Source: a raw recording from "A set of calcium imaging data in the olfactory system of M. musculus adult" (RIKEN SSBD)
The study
In vivo two-photon GCaMP imaging of sensory neuron cell bodies, their axon terminals in glomeruli, and mitral/tufted cells, made to compare activity during different nasal airflow patterns and during odors at several dilutions.

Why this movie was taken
It is one trial of a series with two odors (valeraldehyde, benzaldehyde) under periodic or continuous airflow. Here the odor is valeraldehyde 1:100 with periodic airflow, one artificial sniff per 0.6 s (inferred from labels and, for airflow, signals). The tissue is olfactory bulb, mitral/tufted cells (dendrites in glomeruli, inferred); GCaMP variant not recorded. Both panels show the same 509 x 24 µm strip, 0.66 µm per pixel, enlarged 3x. Top: fluorescence in gray, fixed contrast, lightly smoothed. Bottom: dF/F against the 47-52 s mean, 4 µm blur, offset not subtracted: black no change, red +30%, yellow +80%, white +150% or more, blue -25%, cyan -50%. There are 207 frames, 0.106 s apart, each the mean of 3 scans, from 47.0 to 68.8 s of a 76 s recording. Odor onset, about 54 s, is inferred, not recorded. No motion or bleaching correction, so drift, focus change or bleaching can alter either panel.

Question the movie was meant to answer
Does fluorescence in this strip change with the sniff cycle or around the odor, and if so where, when and in which direction?

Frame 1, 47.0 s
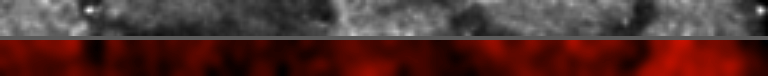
Mitral and tufted cells, the output neurons of the olfactory bulb, each send an apical dendrite into one glomerulus, where its tuft receives glutamate from sensory axons expressing the same odorant receptor. External tufted cells amplify this input, while periglomerular and short-axon cells restrain it. GCaMP reports the resulting dendritic calcium. The strip appears to cross several glomeruli: finely textured territories, mostly some 50-100 µm across, are probably dendritic tufts packed in neuropil, and the dim gaps between them probably juxtaglomerular cell bodies or vessels.

In other work, airflow alone can drive bulbar activity, partly because many sensory neurons respond to mechanical stimulation (PMC7378796). The trial therefore asks whether each 0.6 s artificial sniff paces these dendrites, and whether valeraldehyde then adds to, reshapes or suppresses that rhythm glomerulus by glomerulus.

No odor is expected yet. Most territories already sit about 5-12% above their own 47-52 s mean. The highest, near 20%, is the territory at the far end of the strip, the end away from the long dim stretch; the gaps change little. This unevenness could mean that some tufts are caught near the high point of an airflow-driven cycle. One frame cannot establish a rhythm, and bleaching or focus drift could also raise this early value.

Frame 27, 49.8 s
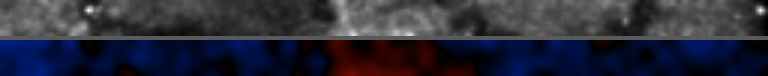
Before any odor is expected, the mitral/tufted tufts are already cycling with the airflow, and different glomeruli do so at different phases. The end glomerulus, next to the long dim stretch, peaks about every 0.6 s, at 47.5, 48.2, 48.7 and 49.3 s, and falls below its mean between peaks. The 48.8 s pattern resembles 47.0 s, three sniffs earlier, so bleaching or one-way drift is now a poor explanation for that early elevation. In a continuous-airflow trial of the same field the 0.6 s rhythm is nearly absent, which supports airflow pulses as its source.

The end and central glomeruli swing widest, roughly +20 to +27% down to -20 to -25%. At 48.0 and 49.8 s the central one is above its mean while its neighbours are below: it rises and falls first, about 0.05 s ahead of most others. Opposite changes with sharp borders argue against tissue motion. Probably its sensory axons respond to airflow sooner, or local inhibition delays its neighbours; "below mean" here is a cycle trough, not proof of inhibition.

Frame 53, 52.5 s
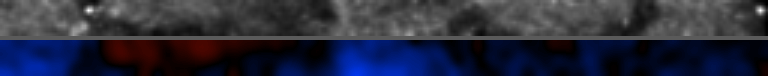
The mitral/tufted tufts keep cycling with the airflow, and the order among glomeruli holds from sniff to sniff. The 49.8 s pattern returns at 51.6 s and the 50.7 s pattern largely returns at 52.5 s, each three inferred sniffs apart. Folded onto 0.6 s, the central glomerulus rises first, nearly all territories are elevated within about 0.1 s (51.1 s), and the central one then falls below its mean. At 52.1 s it is already climbing out of its trough while the end glomerulus and the territory beyond the central one are still near theirs.

A second timing type now stands out. Within the dim stretch between the end and central glomeruli, the half nearer the end glomerulus is still above its mean at 50.7 and 52.5 s, when the central tufts are low. It both rises and falls about 0.07 s after the end glomerulus, so its whole cycle is late; the half nearer the center keeps time with the majority. These are probably tufts of separate glomeruli. Later sensory input is the simplest guess, and a larger share of later-firing mitral dendrites is another. Only a slight sag appears, mainly as smaller peaks in the end glomerulus (about 15-20%), giving a nearly steady rhythm to compare with valeraldehyde.

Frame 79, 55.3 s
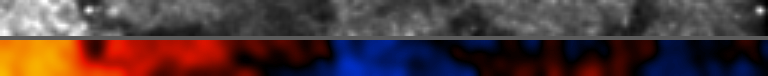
The end glomerulus now breaks from its airflow rhythm, the first response consistent with valeraldehyde reaching the nose. The old cycle holds through about 55.0 s: its tufts peak at only 13-19% in each sniff, fall to about -23% between (53.9 s), and the 54.3 s pattern repeats 52.5 s. They start up at 55.15 s and by 55.3 s have jumped to roughly +60%, while the late half of the dim stretch climbs to about +20-25%. Probably their sensory axons carry receptors activated by the odor and release more glutamate onto the tufts.

The central glomerulus does the reverse, sitting at about -10 to -16% where its cycle normally peaks, and the territories beyond it lose most of their usual rise. Odor-driven inhibition could do this, but in the continuous-airflow valeraldehyde trial of the same field the central and far-end territories dip by about 10% just before the end glomerulus responds. A brief drop in airflow as the odor was switched on is therefore a good alternative. The bright spots stay in place to within about 1 µm, so movement or focus change is a poor explanation for opposite responses.

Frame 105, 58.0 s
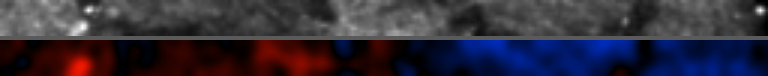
The first odor sniffs excite the whole strip, and then the response narrows to the end glomerulus. Its tufts burst to about +77% at 55.4 s and +93% at 55.8 s, their highest of the interval, then to about +83, +78 and +72% in the next sniffs. They fall to about +15% or less between bursts and are near their mean at 58.0 s. Receptor input probably arrives in sniff-locked bursts, strong from the start and then slowly adapting. The late half of the dim stretch peaks near +60% at 55.5 s and is down to about +20% by 57.8 s.

The central tufts' low state at 55.3 s was not lasting suppression: at 55.8-56.0 s they reach about +36%, the territory beyond them about +46% and the far end about +33%, all well above their pre-odor peaks. The second shared burst, at 56.4-56.6 s, is weaker. By 57.1 s these territories are at or below ordinary peak levels, and by 58.0 s the outer two are about 10% below their means.

The central tufts also lose most of their airflow rhythm, swinging only some 5% either side by about 57 s, with peaks shifted later. Broad initial input overtaken by periglomerular or short-axon inhibition would fit, as would sensory adaptation.

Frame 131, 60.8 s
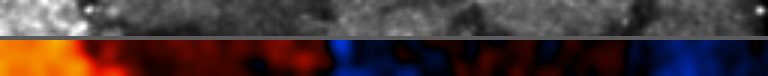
The end glomerulus keeps answering every sniff strongly while the other tufts are damped or sink lower. Its bursts reach about +62 to +69% (near 58.3, 58.9, 59.5, 60.1 and 60.7 s), and its tufts are back near their mean between them (58.6, 59.8 and 60.4 s). This fits odor-enhanced receptor input arriving in sniff-locked bursts, with calcium largely cleared in about 0.3 s.

A slow decline continues: at matched phases, 59.8 s is lower than 58.0 s and 60.8 s lower than 59.0 s, by up to about 10% in most territories. Central tufts slip from slightly positive to below their mean and barely cycle, about 4-5% either side of a falling level compared with 18% before odor. The far-end tufts stay below their mean throughout, while those between these two still pulse weakly. Adaptation of sensory input or periglomerular and short-axon inhibition could explain this. Bleaching alone would not erase a rhythm in one glomerulus while its neighbours keep theirs.

A compact bright body bordering the end glomerulus stays near +30% when its tufts are at their mean, perhaps a juxtaglomerular cell body that clears calcium more slowly.

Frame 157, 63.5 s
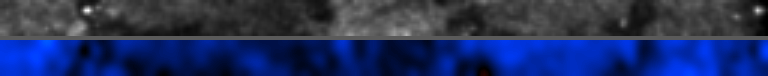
The end glomerulus loses its odor response within about one sniff, and the tufts return to an airflow rhythm. After the last burst at 60.7-60.8 s its tufts fall to about -10% by 61.1 s, and the next peaks, at 61.3, 62.5 and 63.1 s, reach only about +1 to +5%. So abrupt a loss fits valeraldehyde leaving the nose better than gradual adaptation, though odor offset is not recorded.

The central tufts regain their rhythm at once: they are high first at 61.2 s, low by 61.6 s, and again lead the end glomerulus by about 0.05 s. The order is not quite the old one, because the late half of the dim stretch and the far-end tufts now trail the end glomerulus by about 0.1 s, longer than before odor. Peaks are also smaller while troughs are only slightly deeper, so airflow drives these tufts less strongly. Lingering inhibition or sensory adaptation could explain that better than bleaching.

The compact body beside the end glomerulus fades from about +30% at 61.3 s to roughly its mean by 63.5 s, supporting slow calcium clearance or prolonged firing there. The tissue slides sideways by about 1 µm as the odor ends; that alters narrow territory edges but not the broad tufts, and is too small to explain this fade.

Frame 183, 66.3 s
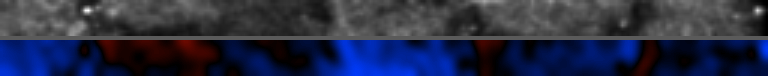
The mitral/tufted tufts have settled into an airflow rhythm close to the pre-odor one but weaker, and the end glomerulus shows no renewed odor response. Most territories rise together at 64.9 s, but only to about +2 to +8%, where the end glomerulus peaked at 13-27% before odor. At 65.3 s the central tufts are again first above their mean. At 63.9, 64.5 and 66.3 s they are low while the late half of the dim stretch is slightly above its mean.

That stretch keeps its two timings: the half nearer the end glomerulus still trails it by about 0.1 s, whereas the half beside the central glomerulus rises with the majority at 64.9 s. Separate glomeruli with different input timing remain the likely reason.

Recovery is uneven. The far-end tufts regain part of their swing, from about 6-7% either side of their mean just after odor to about 10% here, and their extra delay shortens. That fits partial release from inhibition or adaptation in that glomerulus. Elsewhere levels hardly move: 65.3 s is modestly higher than 63.5 s in the end and central tufts, but 66.3 s matches 64.5 s, and the average over each three sniffs stays flat.

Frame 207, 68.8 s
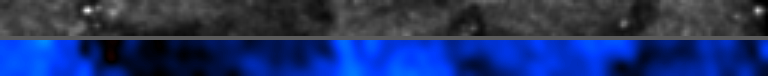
The mitral/tufted tufts end the movie paced by airflow, with nearly the starting order but smaller swings. In the 0.6 s fold, central tufts reach their mean first (67.1 and 68.4 s), most territories join (66.7 s), and the central ones are already slightly below it at 68.0 s while the end glomerulus and those beyond the center are still about 2-7% up. The late half of the dim stretch outlasts the end and central tufts at 66.3 and 67.5 s. This order probably reflects sensory input timing plus local inhibition.

The low values at 68.8 s, about -27% in end and central tufts, fall in the sniff trough and are barely deeper than pre-odor troughs of -20 to -25%, so they need not mean new inhibition. Peaks have stayed at only 0-10%, against roughly 15-25% before odor. Averaged over whole sniffs, most territories have remained some 5-10% below their pre-odor level without sinking further since the odor response ended. Steady bleaching would have continued downward, so weaker airflow drive after odor is more likely.

Over the trial, airflow modulates nearly every territory. The inferred valeraldehyde first lifts the whole strip for one or two sniffs; the large response is then sustained only in the end glomerulus.

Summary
Mitral and tufted cells extend dendritic tufts into glomeruli, where sensory axons excite them and local interneurons restrain them. From 47.0 to about 55.0 s the tufts cycled with the 0.6 s sniff: central tufts led by about 0.05 s, most others followed, and the half of the dim stretch nearer the end glomerulus came last, its whole cycle about 0.07 s behind that glomerulus. At 55.15-55.3 s the end glomerulus jumped to about +60% while the central tufts missed a peak. At 55.8-56.0 s every territory burst together (end +93%, others about +33 to +54%). The end glomerulus then kept pulsing with each sniff, its bursts declining from about +83 to +62% by 60.7 s and falling to near its mean between them. The others faded to or below their pre-odor levels, and the central tufts nearly lost their rhythm. By 61.1 s the response was gone. The airflow rhythm returned with nearly the old order but smaller peaks, up to 68.8 s. Probably airflow input paces the whole strip, and valeraldehyde drives it broadly at first but lastingly through receptor-specific input to one glomerulus.

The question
Largely answered. Fluorescence changes with the sniff cycle in nearly every territory, by about 20% either side of the mean in the end and central glomeruli and 7% in the dim stretch (49.8 and 51.6 s match, as do 50.7 and 52.5 s). Under continuous airflow the same field shows almost no 0.6 s rhythm before odor, so airflow pulses are its likely source. Around the inferred odor, the end glomerulus rises from 55.15 to about 60.9 s; central tufts first miss a peak (55.2-55.6 s), then rise (56.0 s), then flatten and sink (58-60.8 s). A second valeraldehyde trial repeats this sequence. Benzaldehyde under the same airflow instead drives the late half of the dim stretch most and gives the end glomerulus no sustained increase, so the pattern depends on the odor and not just on switching the stimulus. Odor and airflow times remain inferred, there is no blank trial, and a sideways slip of about 1 µm near 61 s limits readings at territory edges.

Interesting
1. Neighbouring tufts keep different places in the sniff, and the dim stretch holds an on-time half and a late half. Separate glomeruli may receive differently timed input. The order is sure, as it repeats in a second trial; its cause is not. Image sensory terminals and tufts together with recorded airflow, varying sniff rate.

2. A compact body beside the end glomerulus stays near +30% between bursts (58.0, 60.4 s) and fades over about 2 s after odor. It could be a juxtaglomerular cell with slow calcium clearance or prolonged firing. Slow decay is fairly sure, identity a guess. Combine cell-type labelling with targeted recording.

3. After the first shared bursts, central tufts lose most of their airflow rhythm and far-end tufts stay below their mean until the odor ends; the central rhythm is back within one sniff. A strongly driven glomerulus may recruit lateral inhibition through short-axon or periglomerular cells. In other work strong lateral inhibition comes from only a few of the surrounding glomeruli (PMC6367436), which could suit so selective an effect. The loss is sure, the mechanism is not: sensory adaptation or odor competing with mechanical drive would also fit. The missed peak at onset may be only a brief airflow change, since the continuous-airflow trial dips just before its odor response. Repeat with blank trials and recorded airflow, silence those interneurons, or activate the end glomerulus alone optogenetically.

